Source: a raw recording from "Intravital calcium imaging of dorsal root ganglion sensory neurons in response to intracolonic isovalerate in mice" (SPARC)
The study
The authors expose the L6 dorsal root ganglion of isoflurane-anaesthetised mice by laminectomy, stabilise the spine, and image sensory neurons by confocal microscopy at baseline and after isovalerate (200 µM) is delivered into the colon through a rectal catheter. They ask whether isovalerate affects sensory neurons innervating the colon, and whether serotonergic signalling is involved; a separate group gets the 5-HT3 receptor antagonist alosetron 10 minutes beforehand. Males and females were used.

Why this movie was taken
It is one recording of many, from the group given isovalerate enema. Grey is GCaMP6s in NaV1.8 neurons (brighter when calcium rises). Single panel, 370 frames from 0 to about 375 s, about 1 frame per second, 1.66 µm per pixel. The movie is lightly smoothed, gamma 0.7, with one contrast for its whole length, set separately from other movies, so brightness cannot be compared between movies. Movement is not corrected. When the enema is given, and which step of the protocol this file covers, is not recorded; it may be uneventful. Which neurons innervate the colon is not marked.

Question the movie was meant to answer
Does calcium in the ganglion's neurons change during the recording, and if so in which cells, when and for how long?

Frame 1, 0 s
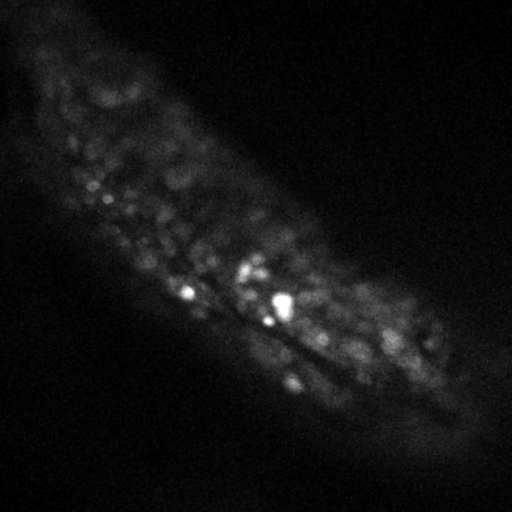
The L6 dorsal root ganglion holds the cell bodies of pseudounipolar sensory neurons, each with one axon branch reaching the periphery and one entering the spinal cord. Neurons expressing NaV1.8, mostly nociceptors, carry GCaMP6s here. When they fire, calcium enters the soma through voltage-gated channels and the sensor brightens, then fades over a second or more, so it reports bursts better than single spikes. Some L6 neurons supply the colon through the pelvic nerve, alongside many serving skin, muscle and bladder. In other work, isovalerate, a product of gut microbes, stimulates enterochromaffin cells to release serotonin, which excites afferent endings through 5-HT3 receptors. The experiment asks whether that signal reaches these somata, probably in only a small subset.

At this moment most neurons look to be at low calcium: many dim, rounded somata lie packed along the ganglion. A few stand out, notably a very bright pair, or one irregular cell, near the middle, with a small bright neighbour, a nearby cluster and another bright soma across the dark band, probably a vessel. These may be firing, or simply hold more sensor or chronically raised calcium from injury during exposure. One frame cannot separate these; a rise and decay would indicate activity.

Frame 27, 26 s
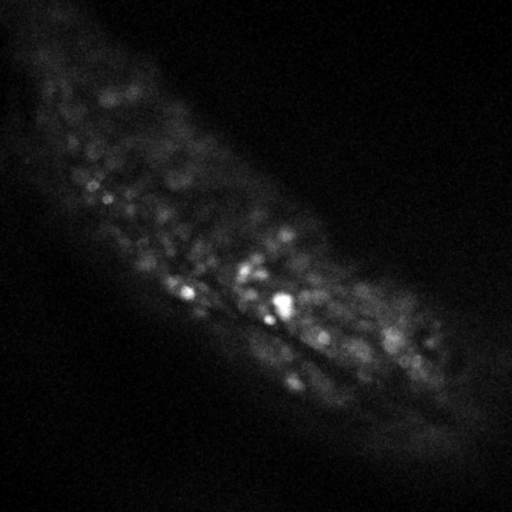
Most of the ganglion's neurons hold steady calcium over these 26 s, with no sign of a shared response. The very bright central pair, its small neighbour, the cluster and the bright somata across the dark band show no discrete bursts, but they lose a little signal over the first 15–20 s. Bleaching of the brightest cells, or calcium settling slowly from a raised level, could do this; the brightest pair is saturated and could hide small changes.

The clearest activity is in a soma near the ganglion's edge, beyond the cluster. Its calcium rises within the first 3 s and decays by about 12 s, then jumps again at 26 s while the cluster beside it stays put. A fast rise followed by a smooth decay over several seconds is what a short burst of firing would produce, because calcium enters quickly and is cleared slowly; breathing moves the ganglion only 1–2 µm and back again within a frame or two.

A few other somata fire as briefly. One across the dark band rises at 22–23 s and is back down by 28 s, and one toward the opposite end is raised from 2 to 8 s. Nothing here ties any of them to the colon or to isovalerate.

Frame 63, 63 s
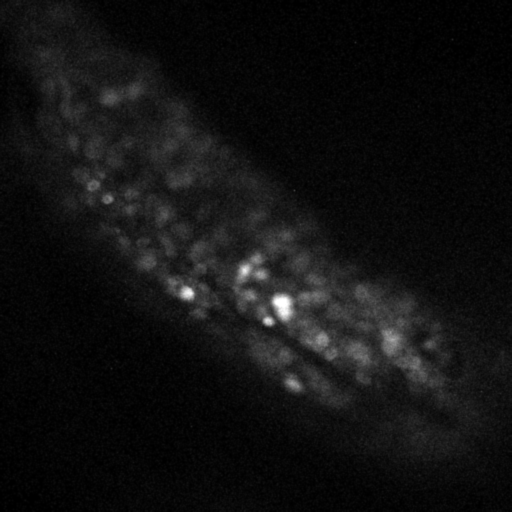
The soma near the ganglion's edge, beyond the cluster, fires in brief, intermittent bursts. After its 26 s rise it is back to rest by about 34 s, then jumps at 37 s and again at 54 s. Each time it rises within one frame and fades over 5–8 s, while the cluster beside it holds steady and the ganglion returns to the same place. That asymmetry fits a short burst loading the soma with calcium that is then pumped out and buffered, and makes a focus shift unlikely.

A second neuron joins late: a small soma beside the dark band, past the bright pair. It shows a small rise at 54 s, climbs from 58 s to a peak near 61 s and is still raised at 63 s, so a short train of firing is more likely than a cell drifting into focus.

A dim soma across the dark band, near the opposite end, also brightens for a few seconds at about 54 s, as it did more weakly at 24 s. The other neurons show no sustained change, so activity is sparse and unsynchronised. That fits spontaneous firing as well as selective afferent input.

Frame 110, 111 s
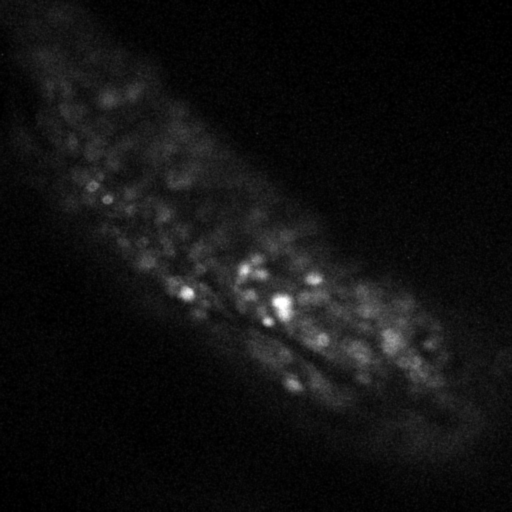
Several neurons now fire in turn, and the strongest is a soma between the bright pair and the ganglion's edge, a different cell from the burster beyond the cluster. It makes small, brief calcium rises at about 67, 79, 84 and 88 s, then climbs steeply from 103 s, is near its peak at 106–108 s and is still high at 111 s. The bright pair beside it stays put, so firing that loads calcium faster than pumps clear it is the likely cause. The burster beyond the cluster fires once, at 72 s.

A larger soma along the opposite margin switches on at 84–85 s, peaks near 87 s and takes until about 96 s to recover, then fires again at 103–108 s. The soma touching the bright cell across the dark band rises with its first burst, at 86 s, and a soma toward the dimmer end follows at 91–97 s. All three decay smoothly over several seconds, as real bursts would. The near-coincidence at 86–87 s could be shared input or chance. The soma beside the dark band is back at rest by 67 s, completing its transient.

Different cells mostly act at different times, which looks more like scattered, independent firing than a common response.

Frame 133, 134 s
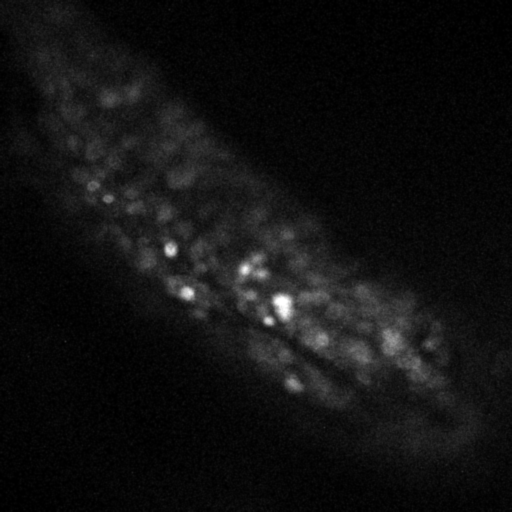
The soma between the bright pair and the edge completes its calcium transient. From its peak at 106–108 s it loses most of its rise by 115 s, is faint at 119 s and has merged with its neighbours by 122 s. A decay over about ten seconds is what extrusion and buffering, reported by the slow GCaMP6s, would produce as firing eases. As it fades, the burster beyond the cluster fires its own separate burst, rising at 115 s, peaking at 116 s and fading over the next several seconds.

A different neuron then switches on. A small soma near the bright one across the dark band, toward the dimmer end, jumps at 128 s, falls most of the way by 131 s and climbs to a higher peak at 134 s, so it fires at least two bursts within six seconds. Its rim outshines its centre, as expected if the sensor is mostly kept out of the nucleus and cytosolic calcium has risen. A soma near the dimmer end also shows a slower rise from 121 to 127 s.

The dim soma across the dark band, near the opposite end, brightens at 116 s, its fourth brief rise after about 24, 54 and 88 s. That spacing of roughly 30 s is regular enough to suggest a rhythmic drive, intrinsic or from a rhythmically active organ. Activity otherwise remains sparse and unsynchronised.

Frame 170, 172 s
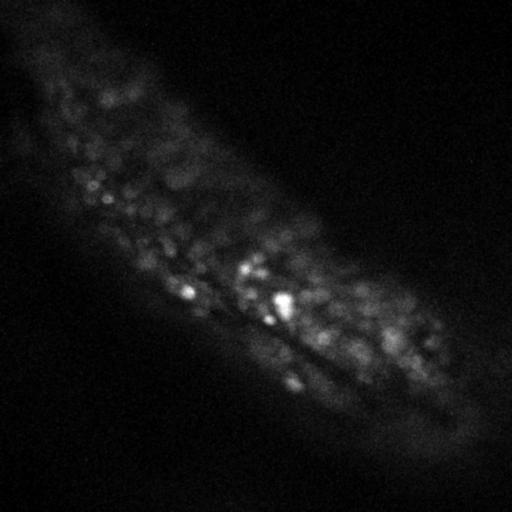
The small soma toward the dimmer end fires in separate bursts rather than one sustained discharge. It falls to its neighbours' level by 140 s, jumps to its full height again at 146 s and decays over several seconds with a smaller burst at 149 s. Weaker bursts follow at 161 s and, more strongly, at 170 s, from which it is still recovering at 172 s. The bright soma close by keeps its shape, so calcium entering during each burst and being cleared within about six seconds explains this better than focus drift.

Activity also appears elsewhere. The soma between the bright pair and the edge makes several modest rises between about 138 and 163 s. A soma toward the dimmer end fires at 140–143 s, and the larger soma on the margin at 152–154 s. The cell touching the bright soma across the dark band rises from 158 s, peaks at 160 s and is nearly recovered by 166 s, a clear burst. The dim soma near the opposite end fires again at about 149 s, keeping its interval of roughly 30 s.

These brief, mostly unsynchronised events still fit spontaneous firing or sparse afferent input; nothing here identifies a response to isovalerate.

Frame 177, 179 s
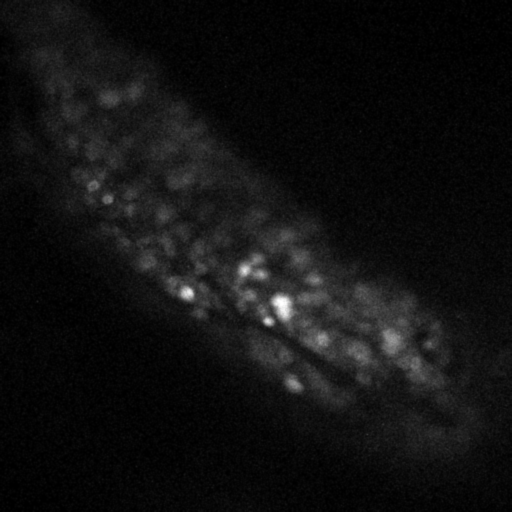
The soma between the cluster and the ganglion's edge, the burster active at 26, 37, 54, 72 and 116 s, undergoes another brief calcium rise. It is at rest through 174 s, stands out most at 175 s, then fades over the next few seconds to only slightly above its neighbours by 179 s. It is brighter at 177 s than at 172 s although the ganglion has returned to nearly the same position, so a short burst explains this better than movement. The slower fade fits calcium being cleared once firing stops.

The soma between the bright pair and the edge probably fires too, but weakly. It is slightly raised at 173–174 s, at rest by 177 s, and rises within a frame at 178 s. The ganglion shifts by up to a micrometre or two around 173 s, so the first rise is less secure; the second is not matched by such a shift and resembles this cell's earlier small bursts.

The constant bright cells are unchanged, and no shared response appears.

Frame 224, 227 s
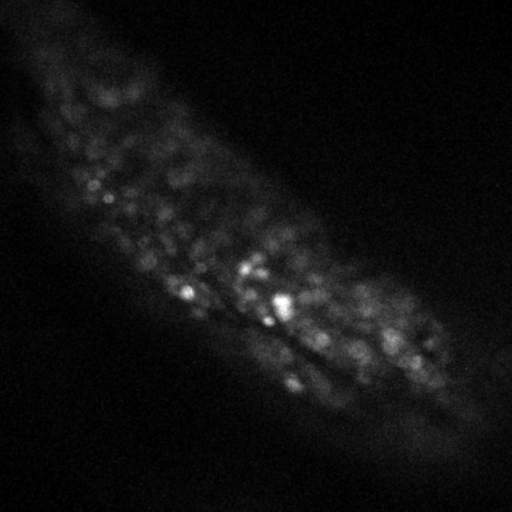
Most of the ganglion's neurons again hold steady calcium, and no shared or sustained response develops over these 48 s. The constant bright cells, including the central pair, the cluster and the somata across the dark band, show no bursts. The neuron between the cluster and the edge settles back among its neighbours, as expected once its last burst ended, and does not fire again here.

A few cells remain active. The soma touching the bright one across the dark band is raised from 184 to 188 s. The soma between the bright pair and the edge is dim at 187–195 s, slightly raised at 202–205 s, then builds in steps from 214 s to a peak at 218 s and is at rest by 226 s, as repeated short bursts would do; the somata beside it barely change. At 226–228 s two somata toward the opposite end rise for a few seconds, probably brief bursts.

The dim soma across the dark band near the opposite end keeps time, rising at about 180 and 211 s. Its interval has stayed close to 32 s since the start, unlike the irregular bursts of the other cells. Rhythmic input from a contracting pelvic organ or an intrinsic oscillation could set this pace. Nothing here identifies an isovalerate response.

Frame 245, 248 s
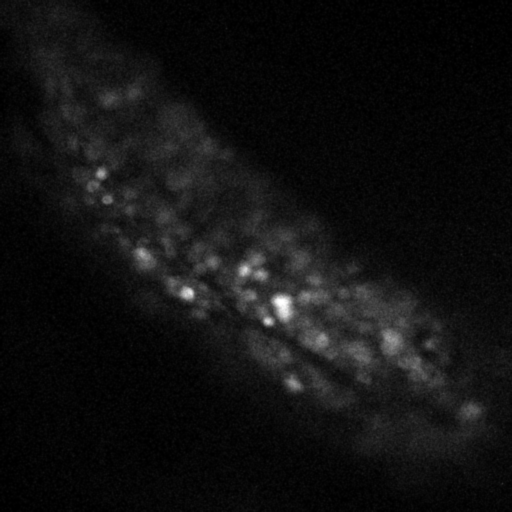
Several neurons raise calcium almost together, the nearest thing to a shared response so far. At 247–248 s a small soma toward the dimmer end, a larger one along that margin, one beside the cluster and one at the opposite tip of the ganglion all jump within about two seconds, and several fainter somata near the edge brighten with them. The central pair, its small neighbour and the cluster hold their position and brightness, so firing in this subset is more likely than whole-ganglion movement; a faint diffuse brightening probably includes out-of-focus active cells. So many onsets in so short a time exceed what this ganglion's independent bursts would be expected to produce, which suggests a common afferent drive, possibly visceral or mechanical. Nothing ties it to isovalerate, and the decay has yet to be seen.

Beforehand the ganglion was mostly quiet, apart from a clear burst at 240–242 s in the small soma that fired at 134 and 146 s, and the regular soma near the opposite end, which rises on schedule at about 244 s.

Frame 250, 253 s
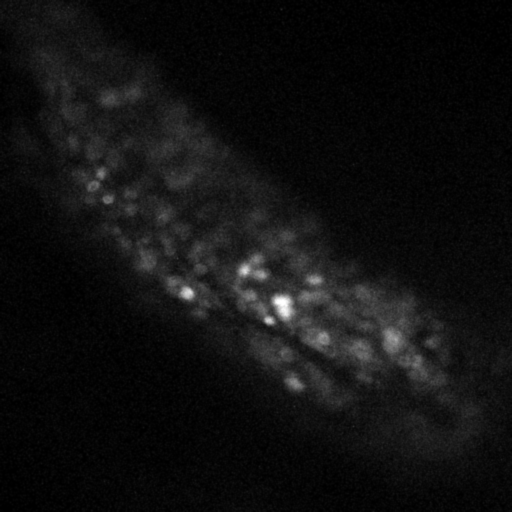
The near-synchronous calcium rise ends cell by cell within several seconds, as a brief burst shared by a few neurons would. The larger soma along the margin and the one beside the cluster fade by 250 s. The cell at the opposite tip is well down by 250 s and nearly lost by 252 s, while the small soma toward the dimmer end stays at its peak to 251 s and is still about half raised at 253 s, so it probably fires for longer. The central pair and cluster stay constant. These staggered declines favour separate firing and calcium clearance in each cell over one whole-ganglion movement.

As they fade, the soma between the bright pair and the edge climbs from 249 to 252 s and stays bright through 253 s. This sustained rise beside steadier neighbours fits repeated bursts. A delayed shared input or independent firing could explain it; neither points specifically to the colon.

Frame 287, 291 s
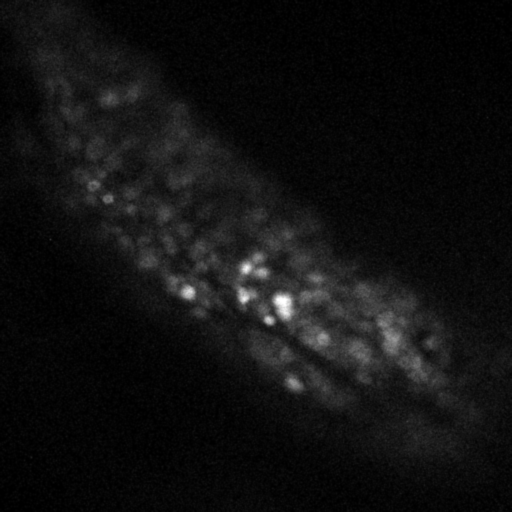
Two of the neurons that rose together at 248 s fire together again. The larger soma along the margin jumps at 256–257 s and the small one toward the dimmer end at 258–259 s, and both recover by about 265 s. A repeat about ten seconds later, in cells some 150 µm apart, strengthens the case for a shared input to this pair, although the wider group does not rejoin.

The soma between the bright pair and the edge has lost its signal by 258–259 s, so its rise lasted about 10 s. The neuron between the cluster and the edge fires one burst at 258 s and is back among its neighbours by 262 s. A soma touching the bright pair rises from 258 s, fluctuates at a raised level from 262 to 272 s and fades by 278 s while the pair keeps its brightness, so repeated firing over about 15 s is likely. The regular soma near the opposite end rises again at about 275 s.

After a quieter spell, a soma toward the opposite end jumps at 286 s, holds for about four seconds and is fading by 290–291 s. As it fades, a soma between the cluster and the dark band switches on abruptly at 291 s, beside steady neighbours. Its decay is unseen, and nothing links either to isovalerate.

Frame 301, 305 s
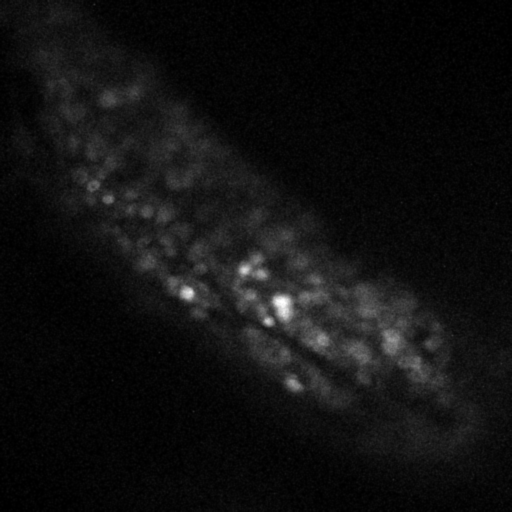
Neurons in the ganglion keep firing one after another, each with its own brief calcium transient. The soma between the cluster and the dark band, strongly bright at 291 s, is about half recovered by 293 s and back near its neighbours by 296–298 s. The unchanged cluster and bright pair beside it support a burst followed by calcium clearance. The soma toward the opposite end that fired from 286 s recovers more slowly over the same seconds.

Meanwhile, the burster between the cluster and the edge rises at 293 s and is mostly back down by 298 s. The soma between the bright pair and the edge builds in steps from about 291 s to 296–299 s and declines by 303–305 s, a slower course that suggests repeated firing. From 304 s a small soma toward the dimmer end newly stands out; its decay is unseen.

Repeated bursts in the same cells fit ongoing spontaneous or irregular afferent activity. This sequence could be chance, and nothing ties it to isovalerate.

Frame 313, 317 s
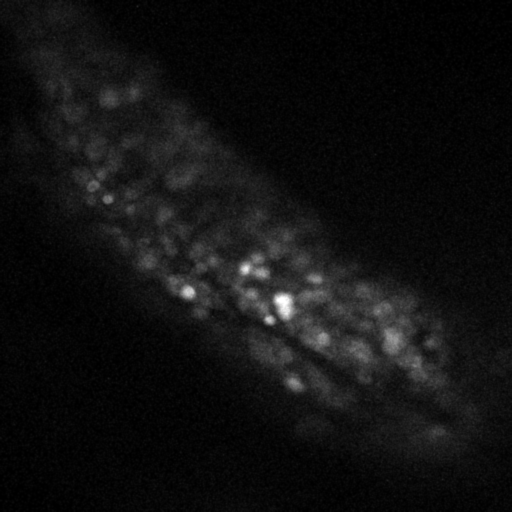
A few neurons raise calcium together again, a smaller event than the one at 247–248 s. Between 311 and 313 s the soma between the bright pair and the edge, a larger soma toward the dimmer end and a small one near that end's margin rise sharply, and the larger soma along the margin rises more weakly, while the central pair and cluster stay constant. The two margin cells also fired together at 248 and 257 s. The larger soma toward the dimmer end is mostly recovered by 316 s. The edge cell stays high to 316 s and is only partly down by 317 s, probably because it fires longer, as in its earlier bursts. A shared input is possible, but with cells this active, this many onsets could also coincide by chance.

Before this, the small soma that stood out at 305 s fades by 308 s, completing a brief transient. At 317 s the regular soma across the dark band near the opposite end brightens again, a little later than its usual interval of about 32 s. Nothing identifies an isovalerate response.

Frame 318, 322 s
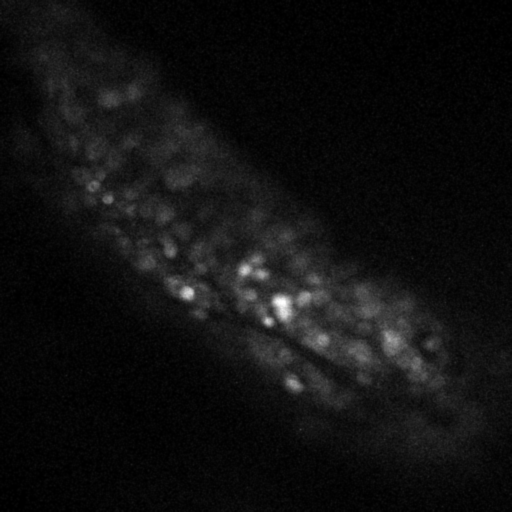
Single neurons again fire in turn, with no shared response across the ganglion. The soma between the bright pair and the edge continues the decline begun after its 311–316 s activity and is only modestly above its neighbours by 322 s. This slow tail fits calcium being cleared after prolonged firing. The regular soma near the opposite end decays from 318 s and is nearly at rest by 320 s, completing another brief transient.

A soma touching the bright pair, probably the one raised at 258–275 s, then switches on: it is low through 320 s, rises at 321 s and stands out clearly at 322 s. The pair and cluster stay constant, so a new burst is more likely than focus drift. A small soma toward the dimmer end also brightens at 322 s. Its near-coincidence with the first could be shared input or chance, and neither decay is seen yet.

Two other somata toward that end show small rises at 320 s that are already falling by 322 s, probably brief bursts.

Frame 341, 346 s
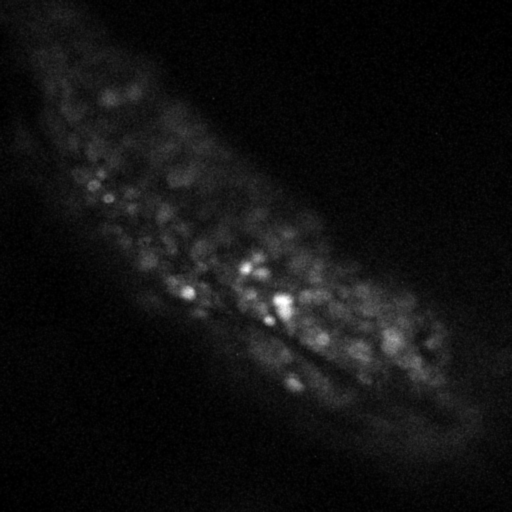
The two neurons that switched on around 322 s complete brief calcium transients. The small soma toward the dimmer end is back among its neighbours by 326 s. The one touching the bright pair is lower by then but stays raised until about 330 s, so it probably fires for longer. Both began together, so a short shared input remains possible, but so does chance.

The burster between the cluster and the edge is raised at 324–326 s and mostly down by 330 s. The steady cluster beside it supports another short burst.

The ganglion is quieter after 330 s but not silent. A small soma toward the dimmer end fires briefly at 332 s. From 336 s the larger soma on the margin rises strongly to a peak near 339 s and recovers by 345 s, and the small one near the dimmer end fires with it, peaking at 337 s. These two rose together at 248, 257 and 313 s, so a recurring shared input to both is becoming more likely than chance. Only the last few seconds are quiet. The pattern suggests intermittent firing without a sustained response, and nothing ties it to isovalerate.

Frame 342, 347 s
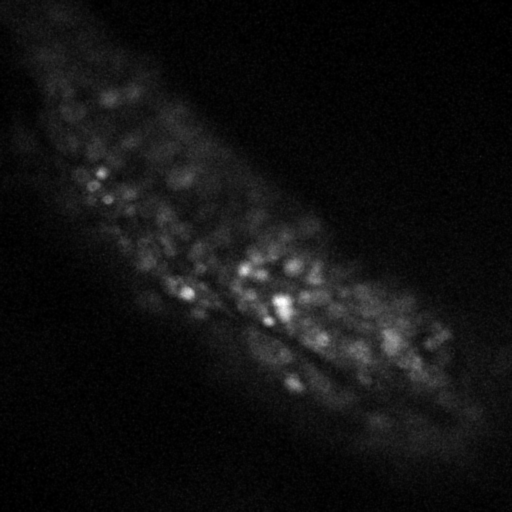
Many neurons raise calcium together within about a second, ending the lull. A soma lying between the cluster and the edge cell near the bright pair, almost silent until now, switches on most strongly. The small soma near the dimmer end goes from faint to clearly bright, the soma between the bright pair and the edge rises, and others brighten beside the cluster, near the dark gap toward the opposite end and across the dark band. The pair, the cluster's brightest cell and the bright soma across the dark band do not change with them, and the rises are confined to individual cells without matching losses alongside.

The ganglion shifts by about 1.5 µm at 346 s, but at 347 s it lies where it did at 345 s, and these cells are brighter than they were then. Firing in a scattered subset is therefore more likely than a change of focus.

Onsets this close in cells from both ends suggest a shared input, such as an afferent volley from one organ, or a movement that stimulates the nerve. Their decay is unseen, and nothing identifies isovalerate as the cause.

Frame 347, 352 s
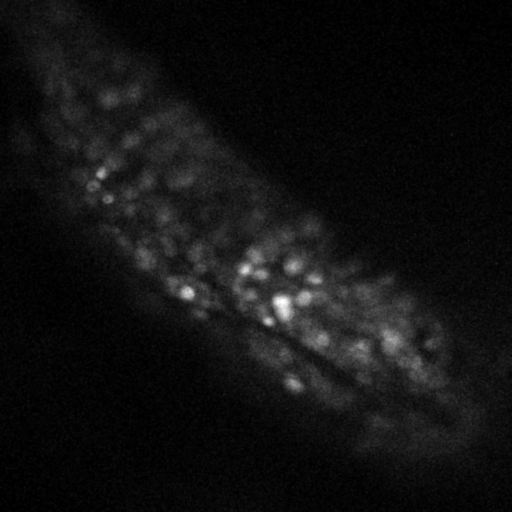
The joint activation spreads into the largest shared event of the recording so far. Since 346 s at least a dozen neurons scattered over most of the ganglion have raised calcium, far more than the independent bursts seen before would be expected to produce at once. They do not move as one. The soma between the cluster and the edge cell peaks at 348 s, falls by 350 s and rises again by 352 s, as two successive bursts would. The small soma near the dimmer end stays at its peak throughout. One near the dark gap toward the opposite end peaks at 348 s and is back by 351 s, a soma toward the dimmer end rises at 347–348 s and falls by about 353 s, and the larger soma on the margin joins only at 350–351 s. Staggered onsets and decays beside a constant pair and cluster favour firing in each cell over a focus shift.

The soma touching the bright pair, probably the one active at 258–275 and 321–330 s, joins last: it begins to rise at 350–351 s and is clearly bright at 352 s.

A shared input that recruits cells with different thresholds or conduction delays could do this. What drives it is not visible, and nothing points to isovalerate.

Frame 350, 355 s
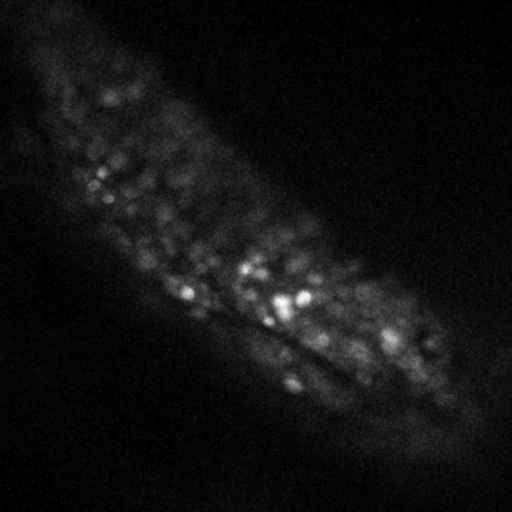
The soma touching the bright pair drives its calcium higher, in one of the strongest transients of the recording. Already raised at 352 s, it jumps by 353 s to approach the pair itself and stays near that level through 355 s. The pair and the small bright neighbour keep their position and brightness, so continued firing, adding calcium faster than pumps and buffers remove it, explains this better than focus drift. The plateau may also reflect GCaMP6s's slow decay, so the firing could already have eased.

It peaks as the shared event wanes elsewhere. The soma between the cluster and the edge cell, the edge cell itself and a soma beside the cluster all lose signal smoothly by 354–355 s, as calcium clearance after their bursts would look. The small soma near the dimmer end stays raised, so it either keeps firing or clears slowly. Recruitment has not quite ended: a large soma toward the opposite end jumps within a frame at 354 s and is already easing at 355 s, a burst of its own.

The activity is thus narrowing from many cells to a few, with nothing identifying isovalerate as its cause.

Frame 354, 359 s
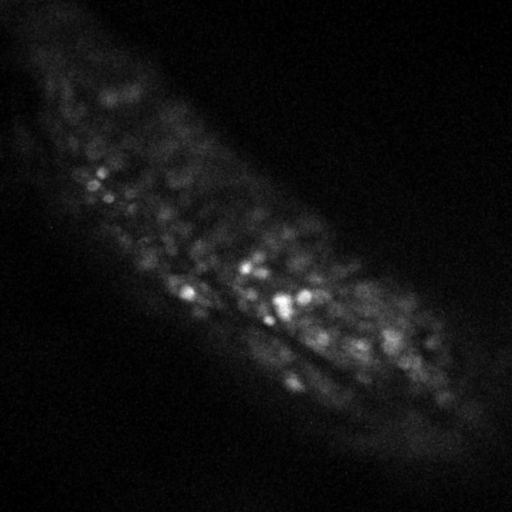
The soma touching the bright pair begins to recover from its strong burst, after about five seconds of high calcium. It dips at 356 s, regains full brightness at 357–358 s and falls at 359 s, though it remains well above its resting level. The pair stays constant, so renewed firing at 357 s followed by clearance is plausible.

The shared event keeps fading elsewhere. The soma between the cluster and the edge cell is nearly at rest by 358 s and the edge cell follows, consistent with calcium clearance. The large soma toward the opposite end that fired at 354 s declines smoothly and is almost recovered by 359 s. A neighbour nearer the dark band, already active at 348–353 s, rises again from 356 to 359 s, and a soma near the tip rises gradually from 355 to a peak at 358 s. Gradual rises in separate cells suggest late firing, though the ganglion starts to shift again around 358–359 s, so the tip cell is less certain.

No new shared response appears.

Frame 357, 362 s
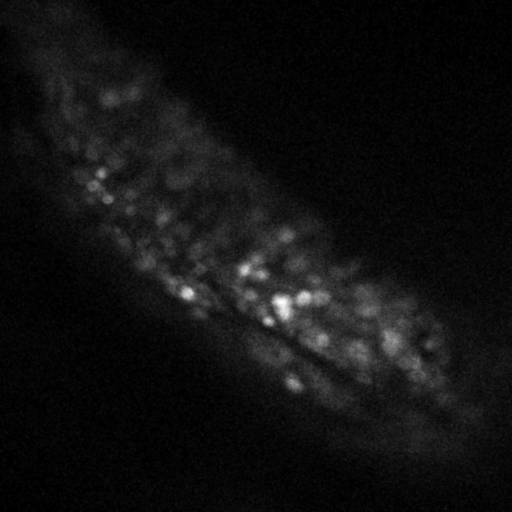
The soma touching the bright pair is still clearing calcium slowly. It dims further by 360 s, then holds at a moderately high level through 362 s, which suggests some residual firing or a slow GCaMP6s tail.

Two other neurons switch on. The soma beside that cell, on the side away from the pair, begins to rise at 358 s and is clearly raised by 361 s. The burster between the cluster and the edge is low at 360 s, jumps at 361 s and is already easing at 362 s, the same quick rise and slower fall as its earlier bursts. The pair and cluster change little, so short bursts are likely, although their decay is largely unseen.

Toward the opposite end, the tip soma and the neighbour nearer the dark band lose signal over a few seconds, as calcium clearance after a burst would look. The ganglion is shifting between frames again here, so focus may contribute. Nothing points to isovalerate.

